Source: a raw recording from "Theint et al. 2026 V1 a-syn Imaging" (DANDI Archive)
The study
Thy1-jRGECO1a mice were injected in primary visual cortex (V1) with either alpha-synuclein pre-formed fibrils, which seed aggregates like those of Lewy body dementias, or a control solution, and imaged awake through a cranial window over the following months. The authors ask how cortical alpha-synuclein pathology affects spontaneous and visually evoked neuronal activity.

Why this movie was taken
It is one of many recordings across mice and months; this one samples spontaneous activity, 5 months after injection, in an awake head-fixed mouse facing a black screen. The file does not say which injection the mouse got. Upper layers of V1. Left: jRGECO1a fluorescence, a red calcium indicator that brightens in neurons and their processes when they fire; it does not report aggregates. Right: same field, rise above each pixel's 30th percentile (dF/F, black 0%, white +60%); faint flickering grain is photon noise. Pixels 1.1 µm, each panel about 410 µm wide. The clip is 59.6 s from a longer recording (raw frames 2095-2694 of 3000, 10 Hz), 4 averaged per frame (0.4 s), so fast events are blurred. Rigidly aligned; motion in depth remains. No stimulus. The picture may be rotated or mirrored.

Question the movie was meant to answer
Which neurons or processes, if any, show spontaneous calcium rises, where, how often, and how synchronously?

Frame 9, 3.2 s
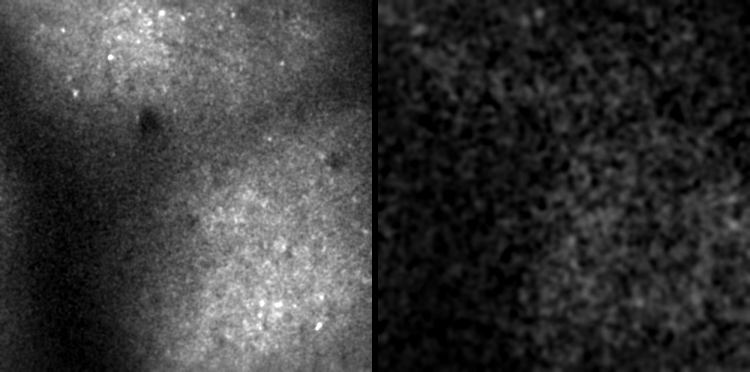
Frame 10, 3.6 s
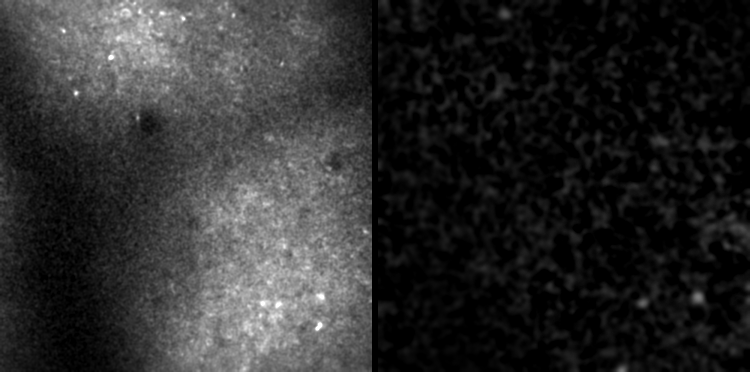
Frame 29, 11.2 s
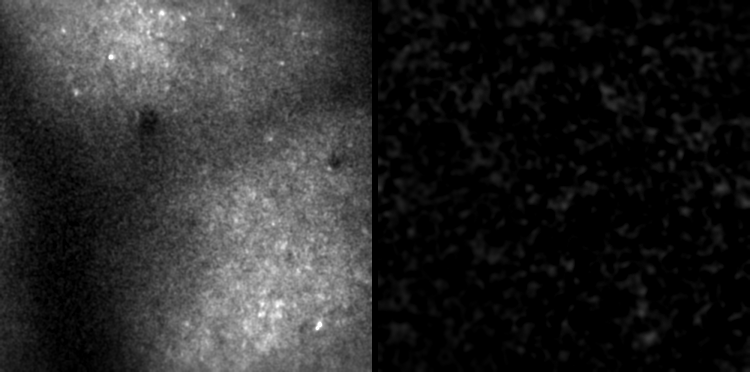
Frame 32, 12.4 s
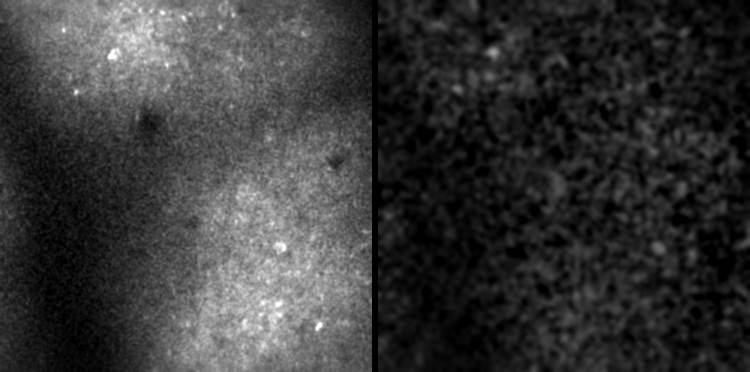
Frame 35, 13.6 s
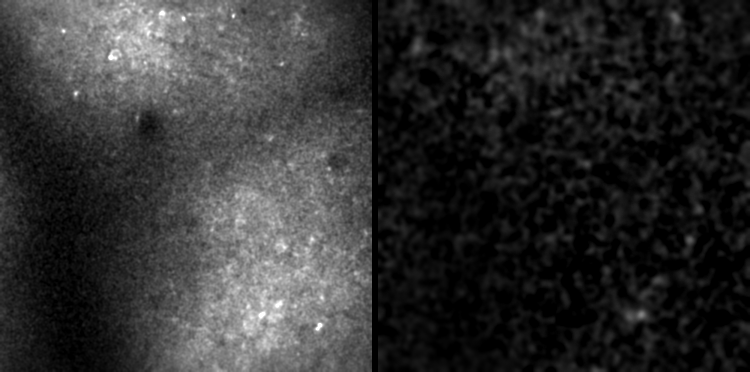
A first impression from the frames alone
A weak companion site appears with the most active lower site again and again. Seen in frames: a small spot at one fixed place is raised with the dominant lower site at 1.6, 18.4, 49.2, 50.8 and 54.4 s. At 38.8 and 42.4 s it is raised while the dominant site is only faint. In the sheets it is rarely raised otherwise. The notes do not describe this pair. Inference: it could be a coupled partner cell, two dendrites of one cell, or two cells sharing one input. At 42.4 s the companion seems to lead, just before the dominant rise at 42.8-43.2 s. The rival is that one depth shift brings both into focus. That is weaker at 50.8 s, where the notes find normal anatomy.

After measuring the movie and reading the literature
Two separate spots flicker together in visual cortex
In one minute of a resting mouse's visual cortex, two cell-sized spots about 87 µm apart tended to brighten together (9 of the fainter spot's 10 clear events), most likely because they are two neurons sharing input, an ordinary kind of co-activity in which neither spot was shown to lead.

What could not be tested comes first: no z-stack, no 10 Hz data, no behaviour, no treatment label, and only 600 of 3000 raw frames. Claims here concern one pair in one minute.

Most active spots in this field fire independently; among about 1,690 pairs more than 40 µm apart the 99th percentile of correlation is 0.28. One pair stands out. The brightest lower site and a dimmer one 87 µm to its inner side correlate at 0.68, with no circular shift above 0.22, and rank first of all pairs. By events, 9 of the companion's 10 have the bright site raised, and 7 of the bright site's 10 have the companion raised. At a looser threshold the second count, 9 of 13, is no longer significant (p = 0.11), so the pairing is frequent, not obligatory. All seven listed frames check out.

Several ways of producing this falsely were tried. Correlation persists without neuropil subtraction, after dropping any one event, and in the unsaturated flank of the bright site. It persists at 0.58-0.63 in frames whose anatomy matches best, though it is a little higher in the poorer frames (0.69), and one event, at 17.6-18 s, falls in badly matched frames. High-pass filtering leaves it. Averaging to 0.4 s can make near events look simultaneous but cannot create repeated pairing.

The proposed lead at 42.4 s is not there: the bright site was already active from 40.8 s, and correlation peaks at zero lag.

What the spots are is inferred. Both are round and 8-10 µm wide, soma-like, broader than 5 of 6 static puncta, and 4 of 20 events are private, against under 3% for sibling tuft branches, which correlate at about 0.92. I favour two neurons with common input (about 0.65), in a loose group, since two weaker partners also survive frame matching. Against this, noise correction lifts the correlation to 0.76-0.85 and those two partners are elongated, so one neuron's compartments remain at about 0.27.

The kind is ordinary. All 5 other movies contain distant pairs at 0.62-0.82; 4 of 5 clearly beat their shift null and 3 of 5 hold above 0.5 in matched frames. Pairwise correlations have been measured in fibril-seeded cortex and were unchanged in stationary epochs (PMC8643497); resting co-active groups in V1 are reported (abstract). The source preprint could not be read. Only this instance is left as new, and nothing ties it to alpha-synuclein.

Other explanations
1) Two compartments of one neuron (about 0.27). For: noise-corrected r of 0.76-0.85, 87 µm fits one arbor (established knowledge), elongated weaker partners, layer 5 expression typically exceeds layer 2/3 in this line. Against: soma-like size; sibling tuft branches in V1 give r about 0.92 with <3% branch-specific transients, against 4 private events in 20 here. Noise, blur and display clipping prevent exclusion.
2) Depth shift or motion as main cause (about 0.05). Against: r 0.58-0.63 in matched frames, events in the best-matched frames. For: slightly higher r in poor frames (0.69); the 17.6-18 s event is in poor frames.
3) Optical or electronic ghost (about 0.01). Strong D frames without C; same offset from 3 other bright sites gives 0.05-0.17.
4) Chance or slow shared epochs (about 0.02). Survives high-pass and within-epoch shifts. Against me: event counts at the loosest threshold are not significant in one direction. Arousal as the shared input is untested.
5) C driving D: not shown; no lag.

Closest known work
Nearest opened: PMC8643497 (passages): fibril-seeded mice, awake two-photon S1 layer 2/3, Pearson correlation of all active pairs against shuffles; unchanged in stationary epochs, raised during whisking. Same: pairwise calcium correlation with circular-shift control. Differs: area, striatal injection, treatment known, populations not one pair. Left as new: only this one pair's instance, not a new phenomenon.
PMC6974354 (passages): V1 layer 5 tuft branches of one neuron r about 0.92; one other-neuron example 0.13. Differs: sparse GCaMP6, 120 Hz, traced anatomy.
PMC6181368 (passages): the Thy1-jRGECO1a lines; layer 5 usually brighter, half-decay 110-180 ms, lysosomal accumulation (may be the static puncta, inference).
PMC8376248 (abstract opening only): spontaneous and evoked ensembles in awake mouse V1 layer 2/3 over weeks; the closest match in kind.
PMC11981947 (abstract opening only): like-to-like wiring in mouse visual cortex.

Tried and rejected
Companion leads dominant: rejected (zero-lag peak, D already active before 42.4 s; hand-chosen windows had C peaking same or earlier in 9 of 10, but the correlation asymmetry points the other way). Depth or motion as sole cause: rejected. Ghost: rejected. Slow epochs: rejected. Population-wide synchrony: other-site mean is unrelated to D or C (-0.09, 0.05). Neuropil subtraction, one dominating event, and display saturation: each tested and rejected. My earlier '18 of 18 frames' count depended on one threshold and centre; replaced by event counts.
Raw data handling: 4-frame averaging can merge events up to 0.4 s apart and make them look simultaneous, and hides short lags; it cannot create the repeated pairing. Alignment and smoothing broaden spots slightly (static puncta still 4-6 µm). The clip is 600 of 3000 raw frames, so stability over the whole recording is untested.

